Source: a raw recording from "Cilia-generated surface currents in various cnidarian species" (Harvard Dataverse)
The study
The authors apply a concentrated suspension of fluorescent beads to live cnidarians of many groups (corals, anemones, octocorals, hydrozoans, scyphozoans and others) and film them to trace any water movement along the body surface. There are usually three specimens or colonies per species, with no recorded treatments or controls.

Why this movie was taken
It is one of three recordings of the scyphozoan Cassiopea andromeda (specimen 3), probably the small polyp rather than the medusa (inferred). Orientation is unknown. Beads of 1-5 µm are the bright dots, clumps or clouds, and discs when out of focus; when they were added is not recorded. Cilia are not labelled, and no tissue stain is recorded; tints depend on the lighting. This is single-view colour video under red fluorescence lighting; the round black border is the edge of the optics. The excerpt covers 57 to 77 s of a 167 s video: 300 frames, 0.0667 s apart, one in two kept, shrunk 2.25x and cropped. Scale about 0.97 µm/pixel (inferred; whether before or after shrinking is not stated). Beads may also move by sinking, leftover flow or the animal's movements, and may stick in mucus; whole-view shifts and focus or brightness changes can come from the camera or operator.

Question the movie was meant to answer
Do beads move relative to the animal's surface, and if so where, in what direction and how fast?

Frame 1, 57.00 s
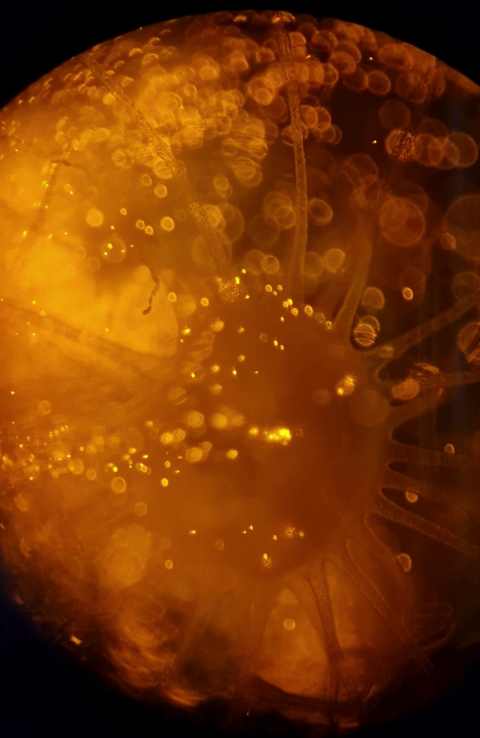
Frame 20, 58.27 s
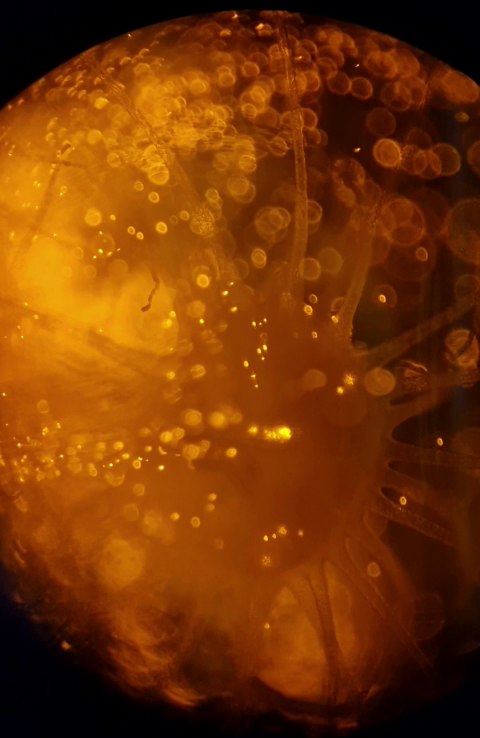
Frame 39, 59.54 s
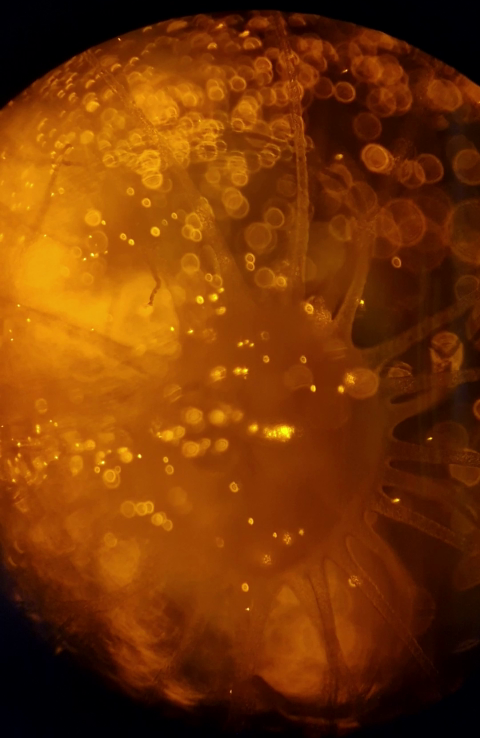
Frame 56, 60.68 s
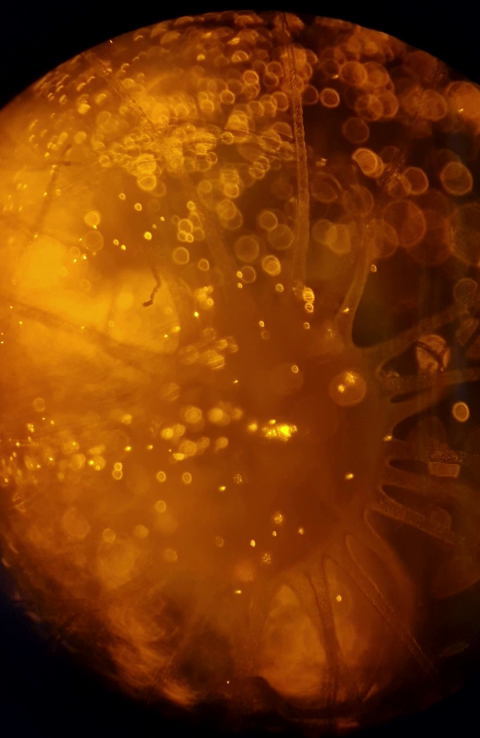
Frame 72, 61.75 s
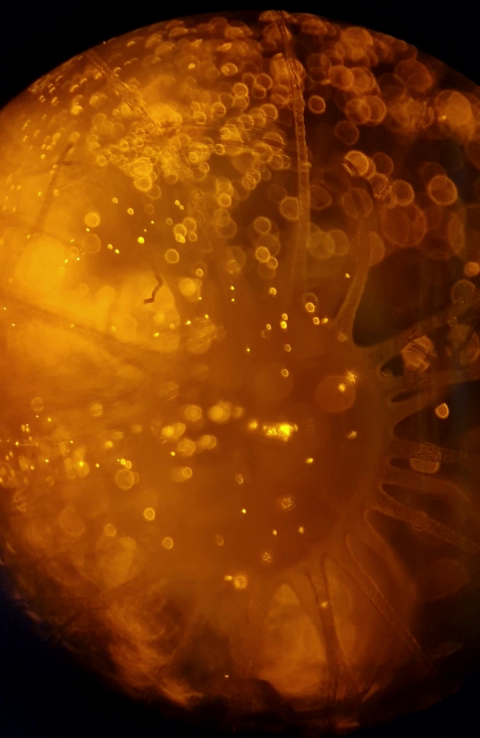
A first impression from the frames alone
Two separate particles loop near the rim with similar periods of about 4-6 s. Seen, from the notes' tracks: one speckled bead turns inward at about 64.8, 70.8 and 75.8 s, and the other turns back at about 60.1, 65.3, 70.1 and 74.1 s. Each sharpens at the rim and breaks into speckles away from it, so each path is probably tilted in depth. Established: scyphistomae have a gastric cavity partly divided by four septa, with a ciliated gastrodermis. Inference: two rolls with similar periods would fit circulation in separate gastric pockets, with swallowed beads as tracers. That would show internal transport during external flow. An eddy trapped behind the body, or between body and dish, could give similar loops.

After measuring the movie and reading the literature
Two beads circling beneath a jellyfish polyp's rim
While beads outside a small upside-down-jellyfish polyp stream past it, two others circle behind its tissue just inside the rim, which could be swallowed beads being stirred in its stomach, but one camera view cannot rule out water trapped behind the body.

The test that would decide this, the beads' depth relative to the body wall, cannot be run on one camera view. What can be shown is narrower: in one polyp, in 1 of 3 movies, two beads circle behind tissue just inside the rim.

The circling is real. The lower bead reaches its outermost point at 57.8, 59.9, 65.4, 69.7 and about 73.4 s. Its heading rotates 4.1 turns in one sense while the loop slips along the rim and tightens. From about 74 s it sits still, which the first reader did not note. The upper bead turns at 64.8, 70.8 and 75.8 s; it stays faintly visible between the first two turns, but its identity at the third is only probable, and two trackers disagree on how far its second pass rotates (0.13 against 1.05 turns). The view does not drift, and the loops were followed in single frames, so projection did not make them. Matched periods are not established: 2.1 to 5.6 s for one bead, 6.0 and 5.0 s for the other.

Where are they? Defocused beads in front of the animal are smooth discs. The loopers break into grains, as light does after crossing tissue. A third bead is grainy under the rim, turns clean at an open gap between tentacles, and then travels inward over the disc. So grain means 'behind tissue', but that bead was outside, so grain does not mean 'in the gut'. Also, of 14 grainy moving tracks over the disc only these 2 loop, and blur does not follow position for the lower bead, so its path is not shown to tilt in depth.

What favours the gut is inference. The source says surface currents in these polyps run from foot to tentacles and mouth, so a bead near the outer wall should be swept over the rim, as the third bead was. Both loopers turn back first, as in a closed space. Against it, nobody saw them swallowed and no wall or septum is visible. I put gastric circulation at about 45%, an outside eddy at about 30%, and pits in the oral disc at about 12%. Cilia as the driver are untested.

Neither other Cassiopea movie shows such loops, a weak negative because views and scales differ and the test only partly catches the upper bead.

The source does not mention loops in the passages read. The nearest paper opened films particles circulating inside black corals. A scyphozoan polyp would be a new case of that known kind. Washing the outside after feeding beads, then focusing through the polyp, would settle it.

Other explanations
1. Eddy outside, behind the calyx or between calyx and dish (about 30%). For: external beads demonstrably pass behind the rim (bead C); a return cell near the substrate is plausible. Against: C leaves over the rim and is not recirculated; A and B never leave the silhouette. Not testable here.
2. Pits in the oral disc, such as the septal funnels of scyphistomae (established anatomy, not checked here; about 12%). For: water-filled, below the disc surface, near the margin. Against: no openings resolved.
3. Beads tethered in mucus and swinging (about 8%). For: A finally stops; B's second pass may be in-and-out. Against: A rotates 4.1 turns in one sense while drifting along the rim.
4. Identity error (about 5%). Unlikely for A (crops); possible for B's third turn.
5. Camera drift or body pulsing: excluded. No drift, and stationary beads beside A do not loop.

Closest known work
Nearest opened: PMC13319206: tracer particles filmed in gastrovascular cavities and tentacles of black corals, cilia-driven, 0-300 um/s, bidirectional in cavities and some tentacles. Same: particles moving inside a living cnidarian. Differs: colonial anthozoans. New, if the inside location were proved: the same kind of stirring in a solitary scyphozoan polyp, as small closed loops near the rim. It cites Gladfelter 1983 (Acropora), not opened.
PMC13111671 (opened): the source; same animals, external currents only; cites Harmata 2013 for octocorals and hydroids, not opened.
PMC10808518 (opened): Cassiopea xamachana polyps have four septal muscles from the oral disc muscle to the stalk; no flow.
PMC4659590 (abstract only): hydroid Podocoryna gastrovascular flow, blocked by a myosin inhibitor; colonial.
Searches on scyphistoma or Cassiopea gastric circulation returned none reporting it.

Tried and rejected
Graininess as proof of being internal: rejected; external bead C is grainy under the rim, and 12 of 14 grainy disc tracks do not loop. Blur radius as a depth gauge for A: r=0.13 with position, 4.06 outward against 4.18 inward. Matched periods: too few, irregular intervals. Peak-climbing tracks of stationary markers drifted off target and were discarded. Speeds stay in px/s because it is unclear whether 0.97 um/pixel applies before or after shrinking. Processing: the max and time-coded projections served only to find the loops, which were then followed in single frames, so projection or averaging did not make them. The 20 s excerpt limits the number of cycles and hides how the beads arrived and whether A restarts. Single-view projection could flatten a helix or an in-and-out path into a loop, or the reverse.

